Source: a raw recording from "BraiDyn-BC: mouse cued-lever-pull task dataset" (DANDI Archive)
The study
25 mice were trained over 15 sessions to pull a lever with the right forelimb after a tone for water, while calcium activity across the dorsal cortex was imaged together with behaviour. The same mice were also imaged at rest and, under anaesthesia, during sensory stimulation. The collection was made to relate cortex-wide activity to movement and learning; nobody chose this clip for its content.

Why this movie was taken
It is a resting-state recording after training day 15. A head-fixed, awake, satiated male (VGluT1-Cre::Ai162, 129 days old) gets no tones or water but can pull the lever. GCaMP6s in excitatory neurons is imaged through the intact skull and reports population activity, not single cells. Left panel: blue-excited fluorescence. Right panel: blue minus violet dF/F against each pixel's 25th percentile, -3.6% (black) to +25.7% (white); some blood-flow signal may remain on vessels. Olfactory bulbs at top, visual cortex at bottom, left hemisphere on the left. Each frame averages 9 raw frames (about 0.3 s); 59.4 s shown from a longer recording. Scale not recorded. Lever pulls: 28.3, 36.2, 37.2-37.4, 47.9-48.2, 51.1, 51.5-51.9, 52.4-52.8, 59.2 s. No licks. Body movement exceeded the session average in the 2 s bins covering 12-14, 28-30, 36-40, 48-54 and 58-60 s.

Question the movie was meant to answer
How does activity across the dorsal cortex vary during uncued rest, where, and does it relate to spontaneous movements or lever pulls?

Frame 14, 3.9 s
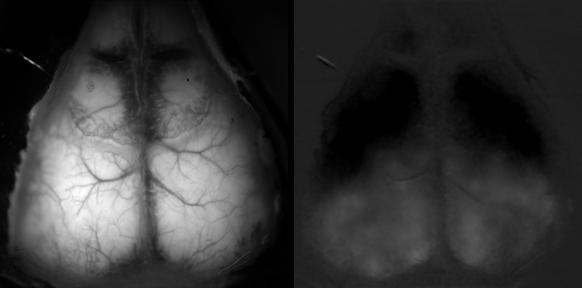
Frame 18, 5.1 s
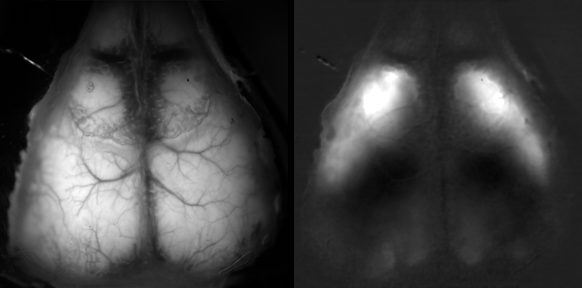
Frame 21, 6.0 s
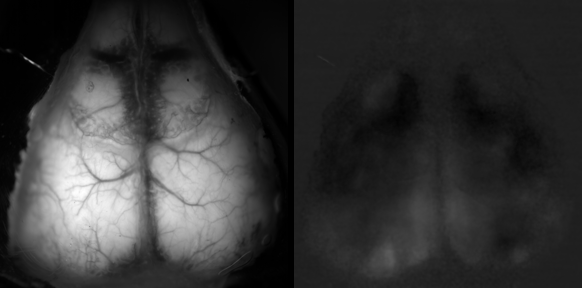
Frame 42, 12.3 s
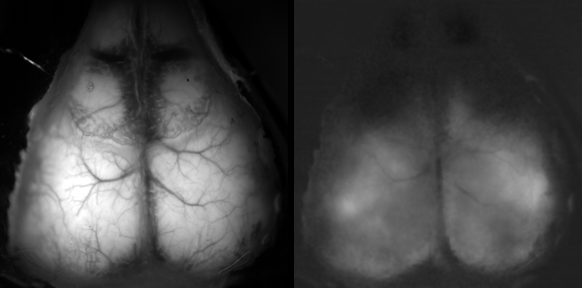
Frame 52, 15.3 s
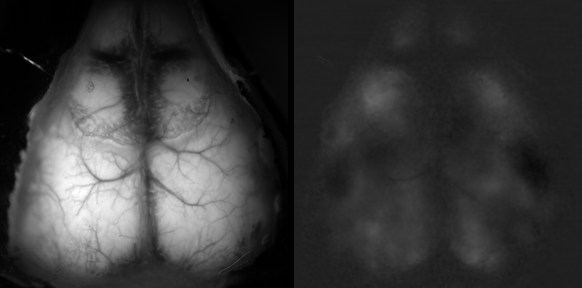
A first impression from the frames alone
A low-activity wave moves front to back, whether it follows a spontaneous burst or a pull. Seen: at 3.9 s, after a burst without movement, the frontal territory is black; by 4.8 s the dark zone lies in central and lateral somatosensory cortex while the front re-ignites. The same displacement follows movement-related bands: frontal low at 13.5, 39.0 and 49.2 s, then lateral somatosensory low at 15.0, 40.5 and 50.1 s with frontal cores returning. The deep troughs at 3.9 and 30.3 s look alike although opposite states came before them. Inference: the trough may be an intrinsic propagating pause, such as a wave of inhibition, adaptation or withdrawn thalamic drive, and not just the aftermath of local firing. Delayed blood flow is an alternative.

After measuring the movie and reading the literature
Low activity sometimes reaches frontal before touch cortex
In a resting mouse, low activity in frontal cortex was followed by low activity in touch cortex in about a third to a half of cases, and in the rest the two mostly fell together or no clear low followed, so a standard travelling wave of silence is not shown.

What came out against the claim. The reader proposed that a low-activity wave moves from frontal to somatosensory cortex in the same way after a burst or a pull. Counting every frontal trough in this movie by one rule, central S1 followed later in only 4 of 15 (blue) or 6 of 13 (corrected), and lateral S1 in 6 of 15 or 7 of 13. The rest were mostly in the same frame. In low-load stretches only 1-2 of 6-7 were later. The deep 25.8 s trough was simultaneous and faded in place. At 3.9 s the two channels disagree on the order for central S1. Four S1 troughs had no clear frontal dip first. Opposite states did not precede 3.9 and 30.3 s.

What is seen. The dark zones are bilateral and present before violet subtraction. Backward displacement is clear at 49.2 s, about 1.1 s from front to S1 in both channels, and the dark centroid slides back at 28.8-30.9 s. A front-first bias appears in four of six movies from three mice and is missing in two. In three of those movies it also occurs in low-load stretches: 17 of 29 frontal troughs, blue, central S1. I therefore drop my earlier statement that it depends on movement, although this movie alone shows it only near movement.

What is untested. Inhibition, adaptation and thalamic withdrawal cannot be tested with this signal, and raw violet was unavailable. My own explanation, that each area goes low after its own peak, was tested over 81-88 troughs and failed as a general rule (r -0.08 to 0.09); it fits two events. The remaining account, two broad patterns alternating with variable offset, rests on the two standing modes in this movie (91% of variance) and does not explain the front-first bias.

Could the processing have made it? Partly. Nine-frame averaging (0.3 s) hides shorter lags, so 'same frame' does not exclude a fast wave, but it cannot create lags of 0.9-1.2 s. The 25th-percentile baseline makes some darkness certain and says nothing about true suppression. Clipping at -3.6% flattens corrected minima, hence the blue check. Subtraction can shift timing, as the channel disagreements show. Wide-field light mixes depths and neighbouring areas. One chosen minute per recording leaves few events.

Nearest paper opened: rostral-to-caudal slow waves in anaesthetised mice (PMC8055070). What would be new is only the partial front-first order of lows in awake mice. The passages read of the source paper do not report it.

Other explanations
1. Each area's low as aftermath of its own activation, ordered by movement; 0.2. For: 49.2 and 30.3 s events; aligned steepest offsets in front and central S1 after bursts at 2.7, 24, 57 s and 1.2-2.4 s later in S1 at 28, 37.5, 48 s (assumed 0.8 s decay; in the 12 s event the difference is 0.6 s; lateral S1 does not follow it at 24 or 28 s). Against; quiet-stretch leads in three other movies.
2. Propagating pause (inhibition, adaptation, thalamic withdrawal); 0.15. For: graded centroid movement at 28.8-30.9 and 48.9-50.4 s; front-first bias in 4 of 6 movies, stronger for dips than for bright phases for central S1; a check does not support the local-aftermath account. Against: simultaneous 25.8 s trough, S1 lows without frontal lows, only 4-7 of 13-15 frontal troughs followed later by S1 here, no bias in 2 movies. Interneuron, thalamic or voltage data would be needed and do not exist here.
3. Blood flow or over-subtraction; 0.05. For: implied violet (blue minus corrected, 8-bit) varies by SD 0.5-2.2%; blue and corrected disagree on order at 3.9 and 13.5 s. Against: sharp dips remain in blue alone. Raw violet could not be tested.
4. Baseline, averaging and excerpt; 0.05 as the main cause (see full report).

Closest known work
PMC8055070 (opened, passages) is the nearest paper with results I could read: voltage imaging in anaesthetised mice, slow waves mostly rostral to caudal. Same direction and cortex-wide scale; differs in state, signal and delta band. Left as new: only a partial front-first order of calcium lows in awake mice.
PMC13738511 / PMC13746218 (same preprint, only abstract text available): a rotational mode at rest predicts whether the mouse pulls a lever after a cue. Same: ordered cyclic resting dynamics in cortex-wide calcium imaging. Differs: no trough path visible; dataset not named in the text seen.
PMC5401891 (opened, passages): slow-wave motifs from anaesthesia to awakening, with posterior-to-anterior motifs increasing toward awakening. Differs in direction, and events are depolarising waves.
PMC8285666 (opened, passages): transient deactivation of orofacial sensorimotor cortex while frontal areas activate, in a trained task. Same: low sensorimotor beside active frontal cortex; differs: cue-evoked.
PMC10120783 (not opened, abstract): M2 in starts and stops of spontaneous locomotion; connectivity, no trough timing in the abstract.

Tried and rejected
Movement-only ordering: suggested by a check in this movie, not supported by quiet-stretch counts in three others, dropped. Local peak-to-trough account as general rule: failed. Dark-centroid drift: backward steps only 56-69% in main and other3-5, about half in other2, and bright zones drift too (output cut before other6). Lagged regression: S1-to-front as strong as or stronger than front-to-S1 in this movie. Display clipping and repeated frames checked. First centroid script failed, rerun. No correction for the many tests.

